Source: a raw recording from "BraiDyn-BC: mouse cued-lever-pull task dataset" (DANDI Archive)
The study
25 water-restricted, head-fixed mice were trained over 15 sessions to pull a lever with the right forelimb within 1 s of a tone and hold it for a water drop, while the dorsal cortex was imaged.

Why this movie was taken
It is one of many sessions collected to link cortex-wide activity with behaviour during learning; this excerpt was not chosen for its content. Awake male VGluT1-Cre::Ai162 mouse VG1-GC#117, training day 14. GCaMP6s in excitatory neurons reports population calcium, not single cells, through the intact skull. Olfactory bulbs at top, visual cortex at bottom, left hemisphere on the left. Left panel: blue-excited fluorescence. Right panel: blue minus violet dF/F against each pixel's 25th percentile in the clip, -6.6% (black) to +23.5% (white); some vessel signal remains. Clip 0-59.4 s, 199 frames about 0.3 s apart, each averaging 9 raw frames, so fast events are blurred. Spatial scale not recorded. Tones: 3.8 and 26.4 s (successful pulls; water at 4.5 and 26.9 s); 19.2, 36.8, 45.1 and 52.7 s (missed). Lever pulls, most with licking, also start near 10.2, 13.1, 14.9, 21.9, 28.8, 32.5, 38.1, 41.2, 46.1, 48.4, 54.0 and 58.4 s.

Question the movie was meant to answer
How does activity across the dorsal cortex vary over time and between regions around tones, lever pulls, licking and water, if at all?

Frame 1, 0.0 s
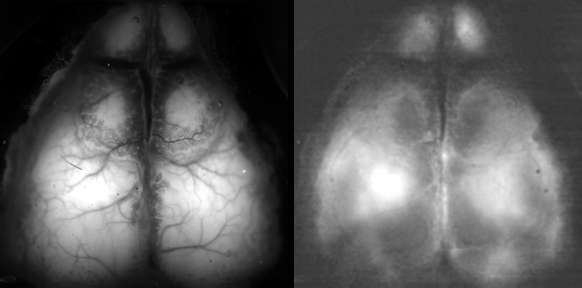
The excitatory neurons of the dorsal cortex form a sheet of linked areas: frontal motor areas behind the olfactory bulbs, somatosensory cortex at mid-level and to the sides, retrosplenial cortex along the midline, and visual cortex at the back. When VGluT1 neurons fire, calcium enters and GCaMP6s brightens, so each spot reports summed activity of many cells and their processes, smoothed by the sensor's slow decay. Because motor output and body sensation are largely crossed, the left hemisphere should carry most of the right forelimb's command and feedback. The experiment asks how tone, pull, licking and water engage these areas in a trained mouse.

The clip opens inside a movement: the lever record shows a pull in its first 0.2 s, and the load sensor shows strong body movement over the first 2 s. The cortex is already active, and unevenly so. Neurons in left mid-posterior cortex, probably limb or trunk somatosensory, are near the top of the range, while the matching right territory is somewhat less raised. Medial frontal patches and much of posteromedial cortex are quieter, and the right olfactory bulb exceeds the left. The left excess fits right-limb feedback, but the strong right side suggests that the rest of the body contributes, and activity this high probably began before the clip. The bright midline follows the sagittal sinus, so it is probably partly residual blood signal.

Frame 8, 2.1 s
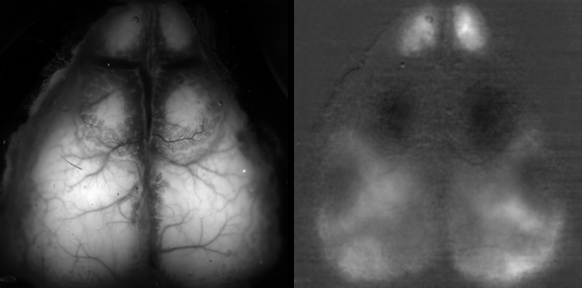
The excitatory network is leaving its raised state unevenly, with frontal motor cortex quieting most while sensory areas at the back and the olfactory bulbs stay active. The left somatosensory focus fades over the two seconds but still exceeds its right partner at 2.1 s, by about the same margin as at the start. The hemispheres look more balanced because both visual areas and a right posterolateral band, probably parietal or posterior barrel cortex, have brightened from about 1 s, with both bulbs rising alongside. The frontal areas of both hemispheres sink to about their own low reference by 1.8 s and fall below it by 2.1 s.

No tone occurs here, and the opening pull ended at 0.2 s. The load sensor shows strong body movement from 0 to 2 s and almost none from 2 to 4 s, so the shutdown coincides with the mouse becoming still. Loss of movement drive plus local inhibition could silence both motor fields together; incompletely corrected blood volume could deepen the dip. Sniffing might drive the bulbs, but breathing is not shown. The midline strip vanished within 0.3 s, faster than GCaMP6s usually decays, which strengthens the case for a vessel or motion origin.

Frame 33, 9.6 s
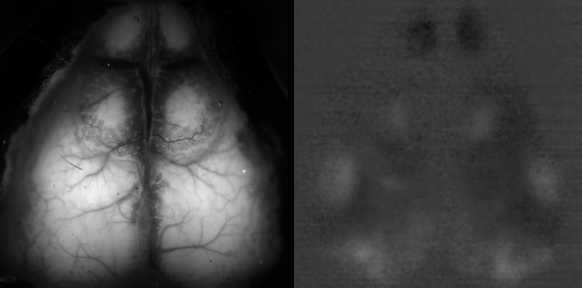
The trained mouse's successful trial recruits excitatory neurons across nearly the whole dorsal cortex, and the network then falls quiet. At 3.3 s parietal and visual cortex are low, while paired frontal patches and lateral fields are faintly raised. By 3.9 s, after the 3.8 s tone and before the lever moves at 4.3 s, lateral somatosensory and visual cortex step up on both sides. That could be a tone response or preparation, though visual cortex was already recovering before the tone. By 4.5 s, with the pull made and water arriving, both hemispheres have risen together.

The strongest parts shift by 6.0 s to mid-level somatosensory cortex, brightest on the left, while medial frontal patches lag. The lever stays pulled and the mouse keeps licking until 6.6 s, so this peak falls during continuing behaviour. The left bias fits feedback from the right forelimb, and the bilateral spread suggests licking, posture and arousal add much. At 7.2 s activity favours right posterolateral cortex, and by 8.4 s most areas have collapsed as body movement stops. By 9.6 s only weak paired lateral, visual and frontal foci remain, and the bulbs are low.

The bright midline returns with vessel-shaped branches, supporting a blood or motion origin.

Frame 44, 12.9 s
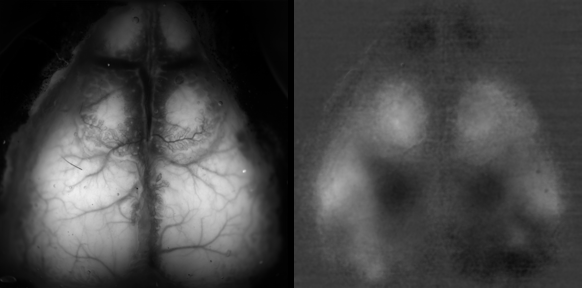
Excitatory neurons across both hemispheres join another broad wave, this time around a pull at 10.2 s with no listed tone or water, so neither is needed to recruit the network. Just before it, at 9.9 s, lateral frontal and somatosensory cortex dip while a right visual patch brightens, so this pull has no frontal lead. By 10.8 s lateral frontal, somatosensory and visual cortex have risen together. By 11.4 s activity concentrates in paired mid-level somatosensory foci, probably limb and trunk, as both bulbs brighten. Near symmetry suggests whole-body movement, posture or licking feedback beyond the right forelimb alone. Midline vessels appear at pull onset and fade before this peak, which fits motion or blood.

The wave collapses by 12.3 s, most deeply in visual and medial frontal cortex. By 12.9 s the balance has reversed: both medial frontal fields and lateral somatosensory cortex are active, while the former foci are low, probably inhibited or losing drive. This 0.3 s average already includes the first moments of the 13.1 s pull. The frontal rise could therefore be preparation, the start of the movement, orofacial movement or a spontaneous shift.

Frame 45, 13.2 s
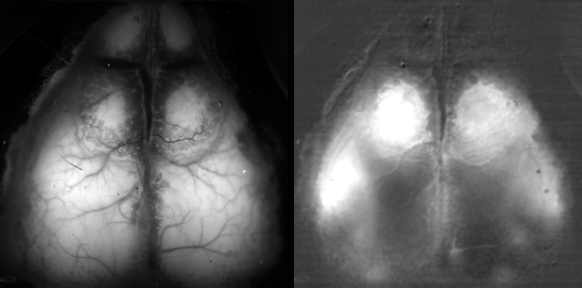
Excitatory neurons in frontal motor and lateral somatosensory cortex surge as the 13.1 s pull gets under way, in the same fields that were already rising at 12.9 s. That earlier average took in only the first 0.1 s of the pull, so some of the rise probably came before it, but blurring prevents calling it a motor command. Lick contacts begin at 13.3 s, within this frame, so the tongue and jaw are moving too. Both hemispheres join, but the left frontal and left lateral fields exceed the display range while their right counterparts rise less. That bias fits crossed control of the right forelimb. The lateral fields may instead serve the face or mouth, since frontal and orofacial areas are active around licking in other mice (PMC8285666).

The mid-level medial foci, prominent after the previous pull, recover only slightly and stay low. If they are limb or trunk areas, their feedback-driven activity probably lags movement onset. Visual cortex contributes only weak posterior patches. Sharp relief along vessels and the midline indicates slight brain movement, but cannot readily explain the broad, smooth surges.

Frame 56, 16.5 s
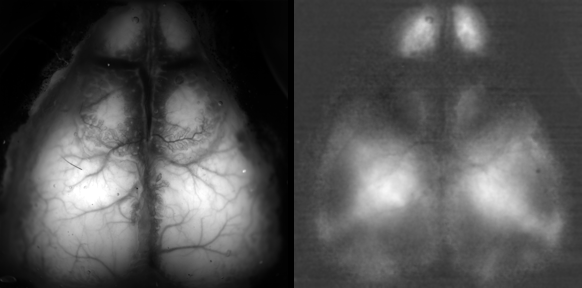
Excitatory activity passes from frontal and lateral cortex to the paired mid-level foci, probably limb or trunk somatosensory cortex, which then stay active. The 13.2 s surge falls to about a third in frontal cortex by 13.8 s as the foci rise, supporting a sensory lag behind movement. That fall is fast for GCaMP6s, so motion or blood signal may have inflated the surge. The right focus is stronger first, which right-forelimb feedback alone would not predict.

Around the 14.9 s pull, both hemispheres brighten together by 15.0 s, with another brief midline vessel signal, but frontal cortex rises only modestly. A strong frontal surge therefore does not accompany every pull. Frontal activity then fades to weak medial strips while the left focus holds a plateau through 16.5 s and the right wanes slightly. The lever is released by 15.3 s, yet the load sensor shows strong body movement throughout 14-18 s, so continuing limb, trunk or postural input explains the plateau better than slow sensor decay. Both bulbs brighten from 14.4 s, about half a second after the foci rose, dip near 15.6 s and climb again, possibly through sniffing.

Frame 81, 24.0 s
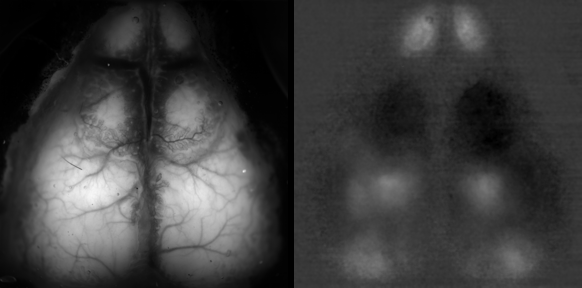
Excitatory neurons fall quiet before the missed tone, then rebuild activity in a different set of areas. The mid-level foci fade by 17.7 s and are nearly gone at 18.9 s, while the bulbs stay high. The 19.2 s tone thus meets a quiet cortex in a still mouse, and no area rises clearly in the next half second. At 19.8 s paired frontal fields and the strips beside the midline rise weakly, with lateral fields following, too late and too slow to assign to the tone.

The frontal fields then hold steady while the lateral fields strengthen by 21.6 s, just before the 21.9 s pull. The load sensor is near its floor from 18 to 22 s and no licks are recorded, so this pattern suits slow preparation, facial movement or a resting state more than whole-body movement. Left visual cortex also flares, cause unknown. By 22.8 s activity has moved to lateral frontal and somatosensory cortex, stronger on the left, again consistent with right-forelimb feedback following movement.

At 24.0 s both frontal fields drop below their reference, while mid-level foci, visual patches and bulbs stay active. Bulbs and frontal cortex have now traded places repeatedly, as at 2.1 s, suggesting alternating brain states, perhaps linked to sniffing.

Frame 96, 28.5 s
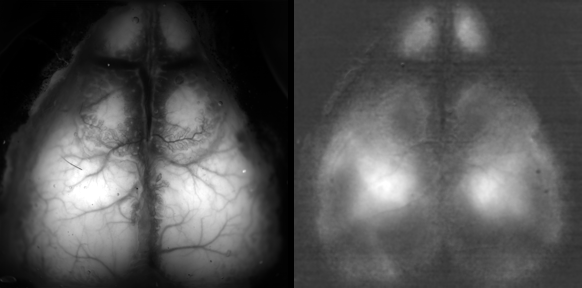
Excitatory neurons quiet region by region before the tone, then the second successful trial recruits them, again ending in the mid-level foci. The trough moves from frontal cortex at 24.0 s to lateral somatosensory cortex by 24.6 s, as if inhibition or lost drive followed the earlier activity through the same areas. Faint paired frontal strips recover by 25.2 s while the body is still. The foci, visual patches and bulbs fade, so the 26.4 s tone meets a nearly silent cortex. The missed 19.2 s tone did too, so a quiet cortex alone does not predict success.

Unlike in the first trial, lateral and visual cortex barely rise between tone and pull; the increase starts with the pull at 26.7 s. By 27.0 s, just after water, lateral frontal and somatosensory cortex rise in both hemispheres, with the usual midline vessel signal. Activity then concentrates in the mid-level foci, strongest on the left, still rising at 28.5 s, after the lever is released and licking stops near 27.8 s. Medial frontal cortex lags. Because the load sensor stays high, this late peak fits body or postural feedback better than a tone response.

The bulbs stay low at reward and brighten only from 28.2 s, after the foci, which weakens the alternating-state idea.

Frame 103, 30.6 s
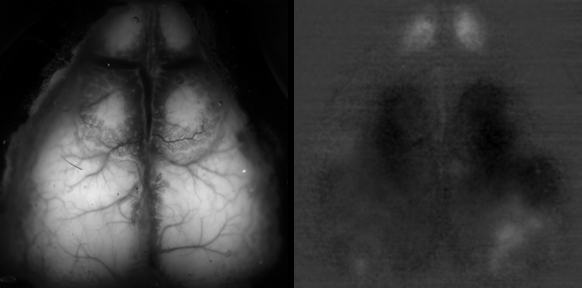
Excitatory neurons around the 28.8 s pull build only slightly on activity already present, then the whole cortex shuts down within about 1.5 s. Frontal and lateral fields rise modestly to 29.1 s while the mid-level foci, already strong, stay high. This pull therefore joins an ongoing active state, instead of starting a new wave. No lick contacts accompany it, but the load sensor is high from 28 to 30 s, so body or postural movement is the likeliest source.

The decline starts at 29.4 s, when the medial frontal fields halve while the foci lose only a fifth, and is steep everywhere by 30.0 s. Frontal cortex drops below its reference first, right before left, while lateral strips and the foci outlast it; by 30.6 s both frontal fields and right lateral somatosensory cortex are deeply low. The load sensor falls to its floor after 30 s, so the shutdown accompanies the end of movement. Loss of drive plus local inhibition would fit this order, and blood volume rising after activity may deepen the dip.

A right posterolateral patch, probably parietal or posterior barrel cortex, brightens by 30.6 s as its neighbours darken, recalling 2.1 and 7.2 s. The bulbs peak with the cortex but fade more slowly, so partly independent drive explains them better than strict alternation.

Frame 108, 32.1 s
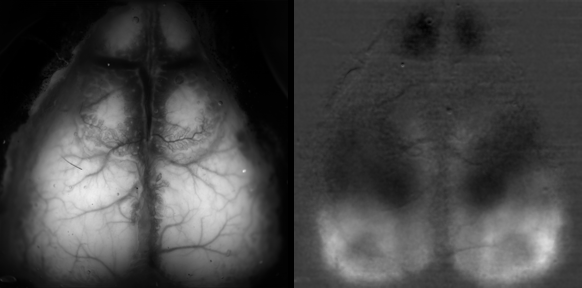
Excitatory neurons finish a front-to-back shutdown, then both posterior cortices switch on together just before the 32.5 s pull. Frontal and mid-level cortex are deepest at 31.2 s. Frontal areas then recover first, while the trough lingers around the mid-level foci and reaches visual cortex, left before right. This repeats the order seen at 24 s, as if each area's low phase follows its own earlier activity. The right posterolateral patch peaks at 30.9 s and fades, so it did not seed the later wave directly.

Between 31.8 and 32.1 s visual and neighbouring posterior cortex jump from low to high in both hemispheres, suggesting a shared input: a visual change, arousal or unlisted movement. Each side forms a ring around a dimmer centre, probably primary visual cortex still emerging from its dip, or less strongly driven than surrounding areas. Slight motion edges vessels but cannot readily make this pattern. Frontal cortex is only near reference, so this lead-up differs from that at 12.9 s. The bulbs fall below reference, again independent of posterior cortex.

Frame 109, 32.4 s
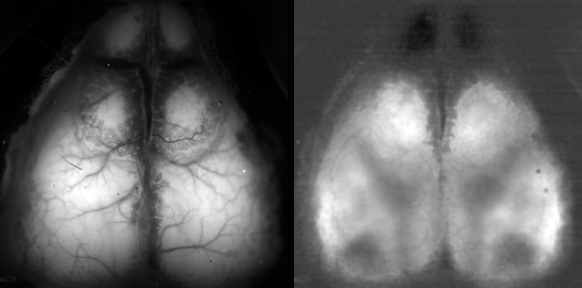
Excitatory neurons in frontal motor cortex join the wave about 0.3 s after posterior cortex, and activity now spans both hemispheres. Frontal fields jump from near reference to the top of the range, higher on the left, while lateral somatosensory cortex also rises strongly. The order is therefore posterior first, unlike the frontal and lateral rise around the 13.1 s pull, so these pulls do not share one fixed starting point. The left frontal bias fits right-forelimb control, but this averaged frame spans the 32.5 s pull onset, so preparation and execution cannot be separated.

The mid-level foci recover from their trough but stay below their surroundings, as at 13.2 s, supporting a later, feedback-driven role. The visual centres remain dim while their surroundings stay active, which favours weaker drive or local inhibition there over simply a late start. The midline vessels that brighten around other pulls have not brightened yet, so that vessel signal cannot explain this surge. The bulbs stay low, outside the shared cortical drive.

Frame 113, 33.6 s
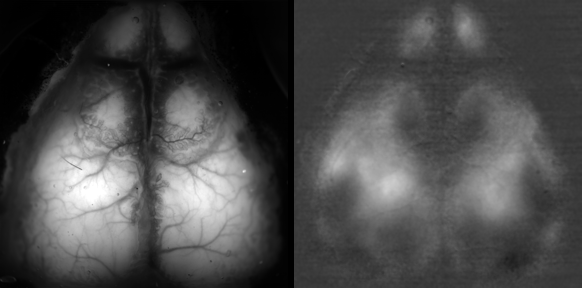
Excitatory activity leaves the posterior and medial frontal cortex after the pull and settles in the mid-level foci, again fitting limb or trunk feedback that lags movement. At 32.7 s the wave is nearly uniform and the foci are filling in. By 33.0 s lateral posterior cortex, first to switch on, has largely switched off, too fast for GCaMP6s decay alone, so motion or blood may have inflated the wave. By 33.3 s both foci stand out, the left brighter, in line with right-forelimb feedback. The right one grows partly forward from a patch already active at 32.4 s, so it is not purely a late response.

Medial frontal cortex falls while lateral frontal cortex persists. Lever and lick contacts both end at 33.1 s, so facial movement without licking, posture or slow decay must carry that remainder at 33.6 s. The right visual centre never recovers, favouring weak drive or inhibition over a late start. The bulbs brighten from 33.0 s, right first, as cortex declines. Posterior midline vessels brighten weakly at 32.7 s, after the surge, so the usual vessel signal accompanies this pull without having caused it.

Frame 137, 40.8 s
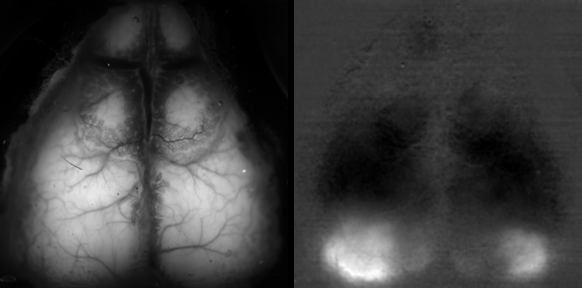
Excitatory activity passes through the whole cortex around another pull and ends concentrated in visual cortex. The mid-level foci stay bright to 35.4 s, while frontal and lateral cortex sink below their reference around them, and fade by 36.0 s. The bulbs stay high, so bulb drive outlasts cortical drive. The missed 36.8 s tone again meets a quiet cortex. Frontal fields begin to rise as it sounds and keep growing; by 37.5-37.8 s paired frontal and lateral fields are strong on both sides around low foci. This precedes the 38.1 s pull, with the body still and no licks, so it is the clearest pre-pull build-up so far. It could be a slow tone response, since this pull comes 1.3 s after the tone, but similar frontal activity occurred without a tone.

Both hemispheres are broadly active by 38.4 s, with the familiar midline vessel signal. Left visual cortex then stands out at 39.6 s and has faded by 40.5 s. At 40.8 s both visual areas flare anew within 0.3 s, left more than right, while frontal and somatosensory cortex are deeply low. This flare comes just before the 41.2 s pull, so it may belong to the next lead-up, or reflect visual input, eye movement or spontaneous activity. The right patch overlaps the territory that stayed dim at 33.6 s, so that tissue can respond strongly. The bulbs are low alongside frontal cortex, further evidence against strict alternation.

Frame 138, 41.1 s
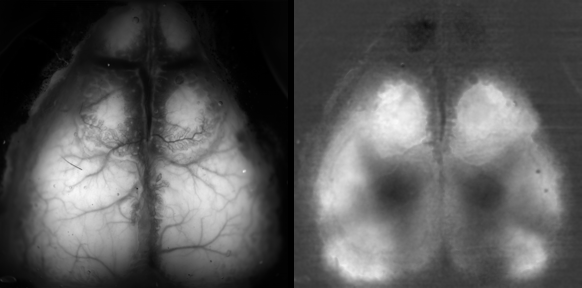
Excitatory neurons in frontal motor and lateral somatosensory cortex switch on together in both hemispheres around the 41.2 s pull, going from below their reference to near the top of the range within 0.3 s. Visual cortex was already active and stays so, which repeats the posterior-then-frontal order of 32.1-32.4 s and supports reading the 40.8 s visual flare as part of the lead-up to this pull, through arousal or an unlisted movement.

The mid-level foci were low too, yet recover only to about their reference. Release from inhibition across the whole cortex is therefore not enough; frontal and lateral areas probably receive selective drive, with limb or trunk feedback still to come. The left frontal field is only moderately stronger, so right-forelimb control explains little of this bilateral surge; licking or facial movement could contribute, although the only lick contact comes at 41.4 s. Averaging again blurs preparation with execution. The left bulb dips further, outside the cortical drive, and the midline vessels that mark other pulls have hardly brightened, so they cannot explain the surge.

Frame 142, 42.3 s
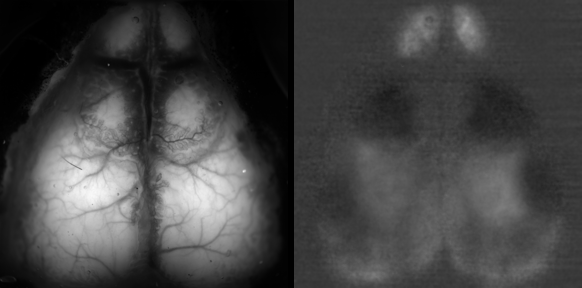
Excitatory activity leaves visual cortex first, then frontal and lateral cortex, and arrives last in the mid-level foci, where it stays modest. By 41.4 s visual cortex has fallen steeply while left lateral somatosensory cortex peaks, well above its right counterpart, so right-forelimb feedback may contribute more than my last note allowed. By 41.7 s the left activity forms a broad band reaching medially, and by 42.0 s the paired foci are the most active cortex. This could be a wave spreading through neighbouring tissue or separate areas receiving input in turn.

The expected late rise of the foci occurs, but the right is slightly stronger, so posture or the other limbs probably contribute. Frontal cortex goes from near its peak to below reference by 42.3 s, with lateral cortex also low. That fits lost drive plus inhibition, but is fast for GCaMP6s, so blood signal may exaggerate it. Both bulbs climb from 41.7 s, right first, as cortex declines, as after the 32.5 s pull; post-movement sniffing is one possibility.

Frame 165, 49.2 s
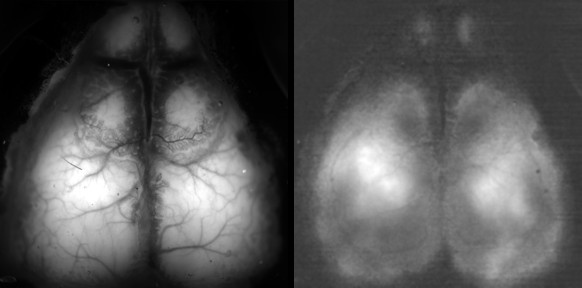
Excitatory neurons run through a near-global shutdown, a patchy recovery and two pull-related waves. By 43.5 s almost all cortex is below its reference. Frontal and visual cortex recover by 44.7 s while the mid-level foci stay low, so the missed 45.1 s tone, unlike earlier tones, meets a cortex already partly active in a still body. Lateral and right visual fields strengthen by 45.6 s while frontal activity holds, but a tone response cannot be separated from this ongoing rise. The 46.1 s pull comes about 1 s after the tone, near the response limit, so the miss need not mean the tone was unheard.

By 46.8 s activity is widespread, strongest in left lateral and posterior cortex, and has mostly faded by 48.0 s. A compact left focus remains, with a weaker right partner, before the 48.4 s pull. By 49.2 s it belongs to a larger two-lobed left territory, led by an anterolateral lobe that also led at 6.0 and 22.8 s. The two lobes lie in the relative positions of forelimb and hindlimb somatosensory cortex in other mice (PMC10097678), though neither is mapped here. The left bias fits right-forelimb feedback, while strong right activity implies wider body involvement.

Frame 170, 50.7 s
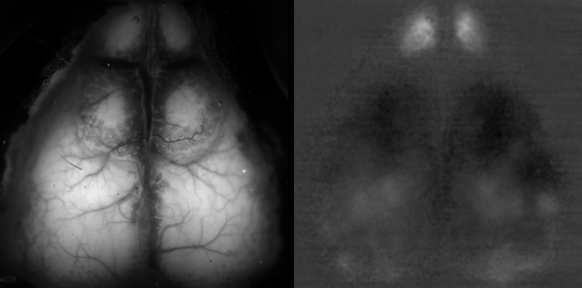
The excitatory network shuts down after the 48.4 s pull, and the left sensory territory comes apart as it fades. Its anterolateral lobe, possibly forelimb cortex, loses its lead by 49.8 s, while the medial lobe outlasts it as a compact focus at 50.4 s, paired with one on the right. The left bias shrinks with it, as expected if right-forelimb feedback ends first while trunk or hindlimb input from posture continues; slower local decay is an alternative.

Decline is gradual to 50.1 s, then steep. Frontal cortex falls below its reference first, deeper on the right, followed by right lateral cortex, repeating the order near 30 s and again fitting lost drive plus inhibition. Posterior visual margins brighten until about 50.1 s, then fade too. A small right posterolateral patch stands out at 50.7 s, as at 30.6 s.

Both bulbs climb to a peak near 50.1 s as cortex falls, like after the 32.5 and 41.2 s pulls, which strengthens the post-movement sniffing idea, though breathing remains unmeasured.

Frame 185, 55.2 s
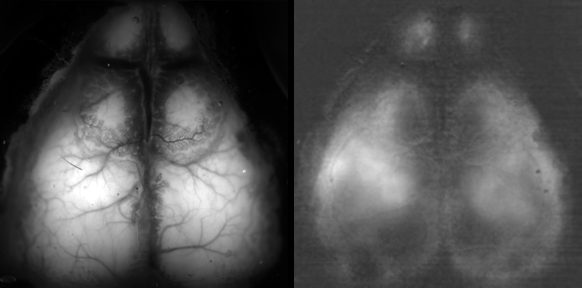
Excitatory neurons finish the shutdown, pass through a patterned low state, and join another pull-related wave. By 51.6 s the trough has reached visual and lateral posterior cortex while frontal fields recover. At 52.2 s paired frontal and lateral fields are active, stronger on the right, around silent mid-level foci. This precedes the missed 52.7 s tone and is fading by 52.8 s, well before the 54.0 s pull. It therefore looks more like a recurring post-shutdown state, perhaps rebound or facial movement, than right-forelimb preparation, further weakening my pre-pull reading. No clear tone response appears.

Visual patches stand out at 53.7 s, again just before a pull, while lateral cortex is low. That pull begins 1.3 s after the tone, so the miss could be a late response. Most cortex is active by 54.6 s, with midline vessels; by 55.2 s the broad left somatosensory territory dominates, supporting right-forelimb feedback. The bulbs rise with the cortex here, so their increase need not await cortical decline.

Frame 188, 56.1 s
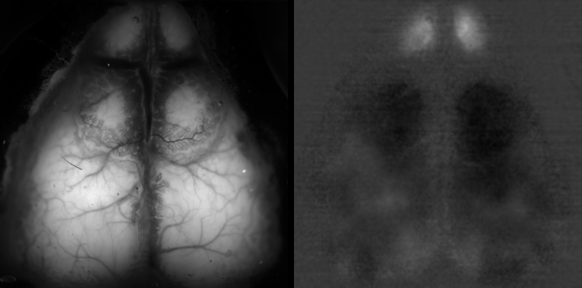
The excitatory network shuts down about 2 s after the 54.0 s pull, and this time the left somatosensory territory fades almost as a unit. Its anterolateral lobe, possibly forelimb cortex, is still slightly ahead of the medial lobe at 55.5 s and 55.8 s, and both reach their reference together by 56.1 s, when only a faint posteromedial trace with a weaker right partner remains. After the 48.4 s pull the anterolateral lobe lost its lead well before the territory faded, so forelimb feedback ending first is not a fixed sequence; here forelimb and postural input may have stopped together as body movement ended.

Decline is mild to 55.5 s, then steep everywhere. Frontal cortex crosses below its reference first, and by 56.1 s the low zone is deeper on the right and reaches back into mid-level cortex. Lost drive plus inhibition fits, but the speed for GCaMP6s suggests blood volume adds to the dip. Weak medial visual patches remain.

The bulbs outlast the cortical wave: the left peaks at 55.5 s and then slips, while the right keeps rising to 56.1 s and overtakes it. Post-movement sniffing remains possible.

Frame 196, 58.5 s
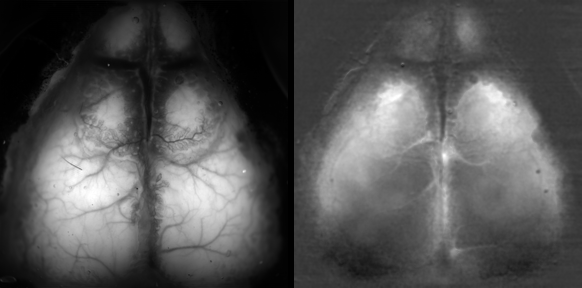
Excitatory neurons complete another front-to-back shutdown, then frontal motor and lateral somatosensory cortex surge in both hemispheres around the 58.4 s pull. Frontal cortex is lowest at 56.7 s; by 57.0 s it is recovering while mid-level and lateral visual cortex are deepest, as if each area's low phase again trails its own earlier activity.

At 57.6-57.9 s most cortex sits near its reference, without the slow frontal build-up seen before the 38.1 s pull, so such a build-up is not needed. By 58.2 s the frontal and lateral fields are high and nearly symmetrical, favouring orofacial or whole-body movement alongside right-forelimb control. This average takes in only the first 0.1 s of the pull, so much of the surge probably began just before it. Visual cortex stays low, so the posterior lead seen before other pulls is not required either. The mid-level foci rise only modestly by 58.5 s, consistent with later limb or trunk feedback.

Midline vessels flare at 58.5 s, after the surge has begun, again suggesting motion or blood. The bulbs fall by 57.0 s, the left below reference by 57.3 s, then recover by 57.9 s, slightly ahead of the cortex.

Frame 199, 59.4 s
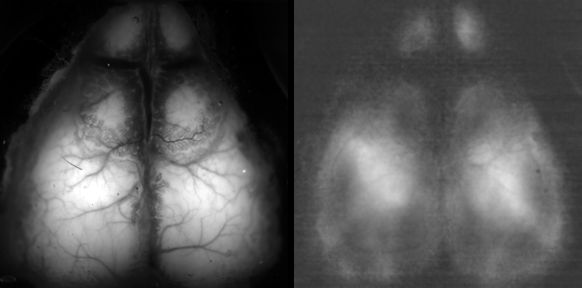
Excitatory activity moves from frontal motor cortex into the mid-level somatosensory cortex of both hemispheres, completing the late sensory phase expected after the 58.4 s pull. Frontal fields fade from 58.8 s, and by 59.4 s the medial ones are only slightly above their reference while lateral frontal cortex keeps about half of its peak. The foci meanwhile strengthen and become the most active cortex. Rising as the frontal fields fall, they probably receive fresh input, such as limb or trunk feedback, not just slow sensor decay.

On the left, the anterolateral lobe, possibly forelimb cortex, brightens alongside the medial lobe by 59.1 s and the two merge. The right territory is almost as strong, so posture, licking or the other limbs probably contribute as much as the right forelimb. Visual cortex recovers only to weak patches, so it plays little part in this pull.

Midline vessels fade by 59.1 s as the foci grow, so motion or blood cannot easily explain them. Both bulbs dip until 59.1 s, then brighten as frontal cortex declines, again compatible with post-movement sniffing. The clip ends before any shutdown.

